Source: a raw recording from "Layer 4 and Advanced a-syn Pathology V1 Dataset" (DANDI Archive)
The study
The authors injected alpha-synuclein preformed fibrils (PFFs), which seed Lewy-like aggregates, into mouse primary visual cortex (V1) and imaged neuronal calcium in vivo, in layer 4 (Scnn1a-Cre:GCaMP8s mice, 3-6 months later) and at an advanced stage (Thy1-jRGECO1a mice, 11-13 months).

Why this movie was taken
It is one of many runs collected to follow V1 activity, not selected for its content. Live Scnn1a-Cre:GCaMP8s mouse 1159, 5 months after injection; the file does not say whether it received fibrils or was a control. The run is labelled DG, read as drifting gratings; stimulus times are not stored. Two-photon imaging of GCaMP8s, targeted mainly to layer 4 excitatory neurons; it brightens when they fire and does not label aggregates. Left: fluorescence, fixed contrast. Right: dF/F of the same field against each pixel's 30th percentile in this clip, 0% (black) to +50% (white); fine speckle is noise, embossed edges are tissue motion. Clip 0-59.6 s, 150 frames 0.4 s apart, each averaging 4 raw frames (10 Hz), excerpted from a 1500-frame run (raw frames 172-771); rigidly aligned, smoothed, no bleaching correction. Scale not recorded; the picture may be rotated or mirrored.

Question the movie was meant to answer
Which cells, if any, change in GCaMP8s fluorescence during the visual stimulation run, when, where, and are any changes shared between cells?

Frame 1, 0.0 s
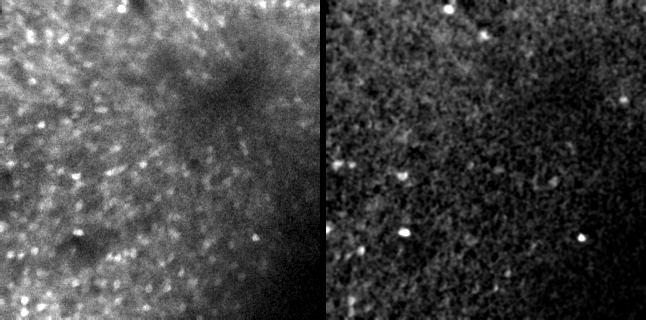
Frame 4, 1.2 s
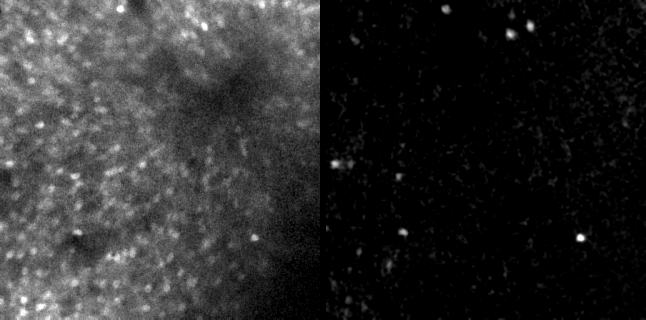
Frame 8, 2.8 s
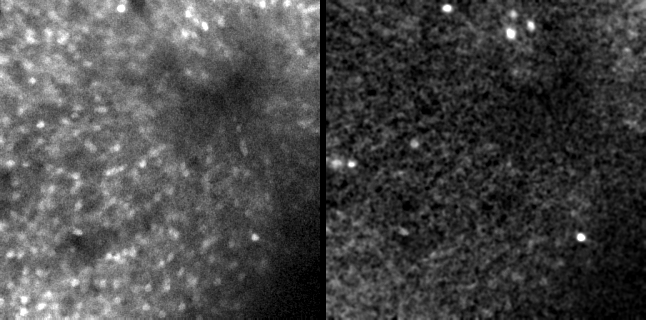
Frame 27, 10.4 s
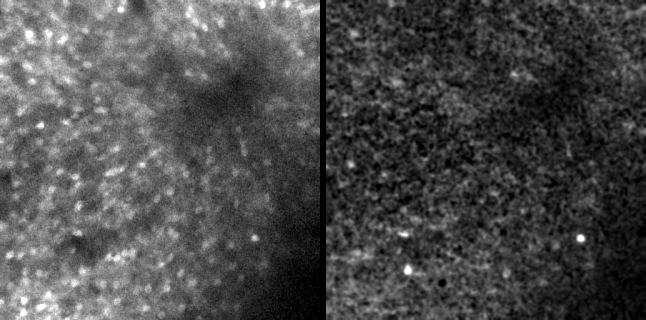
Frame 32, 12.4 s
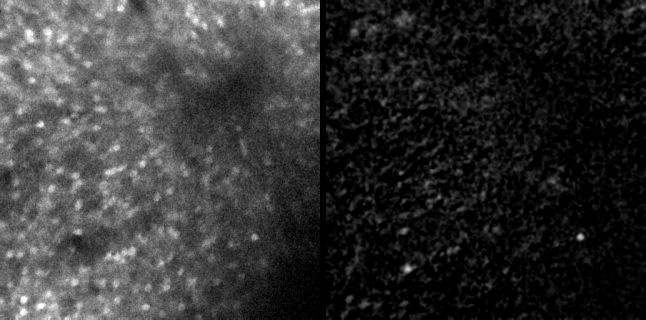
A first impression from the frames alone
A spatially scattered set of layer 4 cells is raised at 0 s and again, together, at 32.0 s. The notes report three cells shared by the two moments. Comparing the sheets adds a fourth, fainter match near the margin beyond the upper shadow, and the weak neighbour of the lower-left cell also recurs. Few cells are raised in either frame, so this overlap looks larger than independent firing would give, and at 32.0 s the cells stand out against falling neuropil. A scattered assembly sharing thalamic or recurrent input, or a repeated stimulus, could explain it (inference). The main alternative is that the tissue returns to the same depth and brings the same cells into focus.

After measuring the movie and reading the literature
Same few visual neurons light up twice, 32 s apart
Four well-separated nerve cells in a mouse's visual cortex brightened together twice, 32 seconds apart, which is eight turns of a 4-second rhythm significant in four of five visual-stimulation recordings, so a repeated visual stimulus is the likeliest but untested reason.

The decisive test, alignment to the stimulus log, cannot be run, so the cause below is inferred.

Four scattered cells are bright when the clip opens and again at 32.0 s: 4 of the 4 named cells, each 19-35% above baseline after local-surround subtraction. Neighbouring cells mostly stay near baseline. At 32 s the four rise over one to three frames and then decay, as calcium transients do; the onset of the first event is cut off by the excerpt. The reader's weak neighbour is doubtful, because its brightness at 32 s belongs to a slower rise.

The sharing is more than independent firing predicts. Six regions are common to 15 and 10 active ones among 416, where 0.36 is expected. With a strict threshold, four are shared and pairs outside these two events share at most two. Several results temper this. The pair was picked by eye. The whole-population match ranks first of all distant pairs only after slow drift is removed, and 117th of 8515 without it. It beats a null that shuffles 4 s cycles (p=0.002) but not free circular shifts. Looser thresholds find larger overlaps elsewhere. The secure finding is therefore the four cells, not a population-wide return.

A 4 s rhythm is the useful clue. Mean fluorescence carries it significantly in four of five stimulation movies, but not in this mouse's other stimulation run (p 0.15) or in the single spontaneous run. Similarity between moments has a 4 s component above neighbouring periods in five of five stimulation movies. The 32.0 s interval is eight cycles, and five of the six other events of these cells fall within 0.4 s of the clock. The simplest reading is that one grating condition was shown twice and drove the same tuned cells, about 0.5. Against it, transients over all cells are not significantly locked, no regular eight-cycle loop is evident, and averaging three or four frames drops this cycle pair to seventh and tenth of 91. The rhythm in this movie is mostly a uniform offset, so monitor light may contribute.

Refocusing is unlikely: residual static structure in the two frames agrees weakly. Frame averaging could not make two moments 80 frames apart alike. An internal assembly, a general phase response and selection all remain possible.

The record reports no result, and no paper for the study was found. Recurring V1 ensembles under repeated gratings are known (PMC8376248). What is left is two joint events in one layer 4-targeted field of a mouse of unknown treatment, so nothing can be said about alpha-synuclein.

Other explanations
1. Internally generated assembly or shared arousal, coinciding with the cycle (0.2). For: members also fire alone; phase locking over all cells not significant. Against: exact 32.0 s interval. No behaviour record, so untested.
2. General response at one cycle phase, not condition-specific (0.12). For: all four have phase-average peaks at the same phase, and r falls to 0.23 after ordinary phase removal. Against: frame 1 resembles the same phase of other cycles at 0.01-0.23, and frame 81 at -0.08 to 0.22, against 0.39.
3. Chance plus selection of the pair (0.12). For: circular-shift best-of-all-pairs null not beaten; ranking depends on drift removal. Against: cycle-shuffle p 0.002; largest strict-threshold overlap.
4. Return to the same depth or lateral motion (0.06). For: over pairs, population similarity correlates with residual static-structure similarity (r 0.33); no z-stack, so axial position is only approximated. Against: residual structure of frames 1 and 81 agrees at 0.099, rank 506 of 8515; neighbours within 25 px have medians -0.9 to 0.5, although L has neighbours up to 4.0 and 3.5.

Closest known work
Nearest: PMC8376248 (opened, passages): mouse V1 layer 2/3 ensembles recurring over 50 repeats of one drifting grating, found by frame-to-frame similarity. Same: returning sets of V1 cells during gratings and the kind of measure. Differs: layer 2/3, known stimulus, many repeats, no fibrils. Left as new: only two joint events in a layer 4-targeted field of one mouse of unknown treatment, which is not a new phenomenon.
PMC4338011 (opened, passages): V1 population vectors to gratings decoded by similarity to other trials. Same: repeated direction, similar vector. Differs: known timing; no layer 4 targeting seen in the passages.
PMC6971207 (opened, passages): Scnn1a-Cre layer 4 calcium responses to gratings. Differs: one-photon prism imaging, familiarity question.
PMC8643497 (opened, passages): fibril mice, awake two-photon imaging of somatosensory layer 2/3, hyperreactivity. Differs: area, layer, question.
PMC11015011 (not opened; abstract opening): V1 ensembles to visual stimuli.

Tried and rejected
- Focus and motion: sub-pixel shifts, structure gain, residual structure, neighbours; does not explain the recurrence.
- Processing: two frames 80 apart cannot be made alike by averaging 4 raw frames, and a low per-pixel baseline would lift a pixel throughout, not twice. The excerpt does matter: it cuts the first event's onset and limits the test to two joint events. My own drift removal raises the population rank from 117 to 1, but the four cells' rises are present with a plain median baseline too.
- Circular-shift null for the lag profile: uninformative, since shifts preserve each cell's own 4 s repeats (inference).
- Fixed 32 s stimulus loop: not supported.
- Phase locking of all transients: not significant.
- Monitor light as part of the 4 s rhythm: not excluded.

